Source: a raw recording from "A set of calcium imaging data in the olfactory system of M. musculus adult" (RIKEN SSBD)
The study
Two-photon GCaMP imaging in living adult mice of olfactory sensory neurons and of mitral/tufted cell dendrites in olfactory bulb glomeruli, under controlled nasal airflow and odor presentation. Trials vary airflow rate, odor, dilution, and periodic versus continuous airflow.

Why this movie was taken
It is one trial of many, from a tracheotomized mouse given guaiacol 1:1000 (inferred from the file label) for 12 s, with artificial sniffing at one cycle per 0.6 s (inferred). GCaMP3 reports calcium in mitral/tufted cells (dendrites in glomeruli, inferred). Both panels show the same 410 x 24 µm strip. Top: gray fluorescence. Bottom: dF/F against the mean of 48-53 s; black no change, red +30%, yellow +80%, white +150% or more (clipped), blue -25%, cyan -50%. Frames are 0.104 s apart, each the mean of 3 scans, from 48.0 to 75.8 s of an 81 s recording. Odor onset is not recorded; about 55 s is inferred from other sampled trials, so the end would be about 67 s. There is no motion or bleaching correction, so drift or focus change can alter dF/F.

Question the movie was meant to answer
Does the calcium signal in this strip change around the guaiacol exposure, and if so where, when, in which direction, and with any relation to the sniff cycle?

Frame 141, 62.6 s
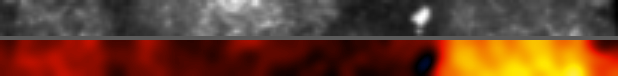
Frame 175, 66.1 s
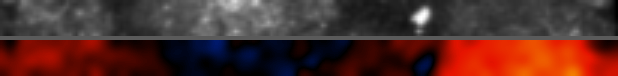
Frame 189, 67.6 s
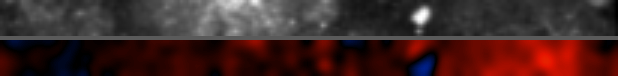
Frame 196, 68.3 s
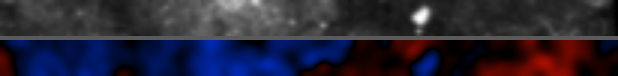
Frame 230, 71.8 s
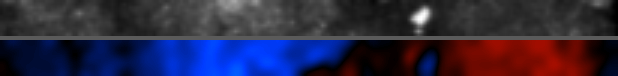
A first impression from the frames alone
The broad core sinks below rest and loses most of its airflow swing, on a slope that crosses odor offset with little step. Seen: core crests fall from about 33% (59.1 s) to 10% (65.7 s) during odor, then from about 4% below rest (68.6 s) to 20% below (71.7 s). Post-odor crests end lower than the pre-odor troughs (11-15% below). The sniff swing shrinks to about 7 points and partly returns (about 13 points at 75.3 s). The other two glomeruli drop steeply when odor volleys stop near 67.5 s; this one mainly continues a slow decline. Inference: the pre-odor mean already contains airflow-driven calcium, so losing that drive would lower both mean and swing. Guaiacol may cross-adapt sensory neurons that also answer airflow, or presynaptic GABA-B or local inhibition may outlast the odor. A baseline loss of about 25% should not by itself shrink the swing by more than half, unless the most active dendrites left focus.

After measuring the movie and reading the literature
Airflow rhythm fades after odor in one glomerulus
In one trial, a patch of olfactory-bulb dendrites that pulsed with each puff of air kept pulsing through a 12 s smell and for one puff after it, then lost about two thirds of its pulse and sank about 20% below rest within about 3 s; why is untested, and a small focus change could have added to it.

What cannot be tested comes first. There is one trial, no air-only control and no reference channel, so cause and mechanism are untested. One measurement also counts against a purely neural reading: lateral displacement begins near 62 s, peaks at 67.7-69 s and retreats by 75 s, close to the time course of the core's loss, and core texture stays altered after registration. A focal contribution is given 0.15.

Before the odor, the broad patch of mitral/tufted dendrites pulses at 1.68 Hz, with crest rises of 20.9 +/- 2.2 points in 11 cycles. It is taken to be driven by airflow itself (inference; airflow-driven bulb activity is established). Guaiacol excites all three patches, and the core's response then declines to near rest. The first reader was right that the core afterwards sinks to about -20%, with crests below the old troughs. In 8 of 8 post-odor cycles and 44 of 44 core columns the rhythm is clearly reduced.

Two parts of the description change. Offset is not inconspicuous: the decline steepens from about -2 to -7 %/s, ending 8-11 points below the odor-period trend. And most of the swing is lost after the odor: it is still 17.6 points late in the odor, and in the one cycle at 67.39 s, without left or right crests, it is 21.8, before falling to 11.6, 10.6, 7.5, 6.7, 6.4 and 5.5.

The loss is graded. The left edge keeps 16.5 of 22.2 points, while the right patch becomes more regularly locked, though 3 of 11 pre-odor cycles there already had rises of 9-13 points. This argues against uniformly weaker airflow. Pixels that dim most are those that pulsed most before odor (r = 0.91), which favors lost activity over focus. Frame sampling could lower a swing by at most about 11%, not two thirds.

Mean and swing fall together, reaching zero swing near -30%. Rest probably includes airflow calcium, so losing two thirds of it can give both effects, and the claimed mismatch disappears.

Simple sensory adaptation should be deepest at offset. The full crest speaks against it, but it is a single cycle, and residual odor, a known hazard, could have driven it; its spatial pattern did not discriminate. Adaptation and delayed inhibition are about equally likely. The nearest opened paper is PMC4585128, on habituation after prolonged odor. What remains new is a fast, uneven loss of the airflow rhythm. The probable source paper could not be read.

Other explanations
1. Focus change (0.15). For: lateral displacement rises from 62 s, peaks at 67.7-69 s and retreats as the core recovers; core texture stays at 0.81-0.84 after registration; small puncta become visible after offset. Against: bright body unchanged (0.998 after registration); displacement peaks while core swing is still falling, and the core minimum comes 2-4 s later; the rhythm changes oppositely to left-to-right in one plane (core down, right more regular); loss map resembles the airflow map. A depth change shared by all patches but affecting the core most is not excluded.

2. Lateral shift alone (under 0.03). Against: under 0.35 pixel per axis against a core 44 columns wide, averaged.

3. Bleaching (under 0.02). Against: gap and bright body do not fall; core recovers.

4. Changed airflow after the odor valve (0.06). For: cadence changes from 1.68 to 1.665 Hz. Against: left edge keeps 16.5 of 22.2 points; right patch rises from 5.5 to about 12-15. A redistribution of flow in the nose is conceivable.

5. Sensory-neuron cross-adaptation or receptor-level inhibition, with or without lingering odor (0.37). For: slow decline during odor, with late-odor rises already low; published cross-habituation between odors; right patch stays about 10% above rest. Against the simple form: the first odor-free crest is full size and the minimum is about 4-5 s after offset. Residual guaiacol in that one cycle would rescue it.

6. Lateral or presynaptic inhibition, or dendritic after-effects (0.35). For: delay and patch selectivity. Against: no direct test; the right patch's strong drive has already ended, so a slow process must be assumed; its post-odor regularity is not wholly new, since 3 of 11 pre-odor cycles had rises of 9-13 points.

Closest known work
NEAREST OPENED: PMC4585128 (passages read). 30 s of odor reduces later glomerular responses to the same or a similar odor in excitatory cells (GCaMP2), attributed to reduced peripheral input. Same: post-odor loss of glomerular response. Differs: odor test pulses from 30 s to minutes later, largely uniform across glomeruli, no airflow rhythm. Left as new: the response lost is the airflow rhythm, within seconds, unequally across patches, after one full-size cycle; in one trial.

PMC8059884 (passages read): mitral/tufted calcium suppression usually accompanies glutamate falling below baseline, pointing to reduced excitatory drive; favors rival 5. Differs: suppression during odor.

PMC6597857 (passages read): artificial inhalation; clean-air responses, and small transients just after odor attributed to incomplete clearance. A caveat to the 67.4 s crest.

PMC13116878 (passages read): airflow contributes to basal glomerular activity; nostril plugging lowers it.

PMC3027679 (passages read): airflow alone patterns rat mitral/tufted firing. PMC7378796: sniff-locking. PMC12506969: airflow and odor integration. PMC3610170: apparent offset responses depend on sniffing, which is fixed here. PMC4219419: opened, no match to the search words. PMC7335155: abstract only, receptor-level antagonism. Iwata 2017: not available.

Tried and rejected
Smooth decline through offset: rejected, slope steepens about threefold. Bleaching: rejected by gap and bright body. Uniform loss of airflow: rejected by neighboring patches. Duplicate or spliced frames: none duplicated; the largest jumps fall at odor onset or early in the odor.

Registration with default optimizer start: stuck at zero in several blocks; redone with a known-shift control. Air-versus-odor spatial fit of the 67.39 s crest: patch correlations 0.93 and 0.92, and unstable coefficients, so uninformative.

Common phase delay after odor read as biology: rejected, it appears in all patches and fits the small cadence change. Left and right decay after offset, about 0.33 s, is too fast for indicator decay alone to explain the core's multi-second sinking. "Right patch newly airflow-locked": narrowed, since 3 of 11 pre-odor cycles had rises of 9-13 points.

EXCERPTING AND AVERAGING: sampling a true 20-point sinusoid at this frame spacing gives 17.7-19.9 points, so sampling cannot produce a two-thirds loss. The 4 um blur is small against the core. Averaging 3 scans lowers swing equally before and after. The narrow strip hides the patch outline and depth; the excerpt ends before full recovery; dF/F is taken against a pulsing baseline, which is why "below rest" means below an airflow-driven mean.

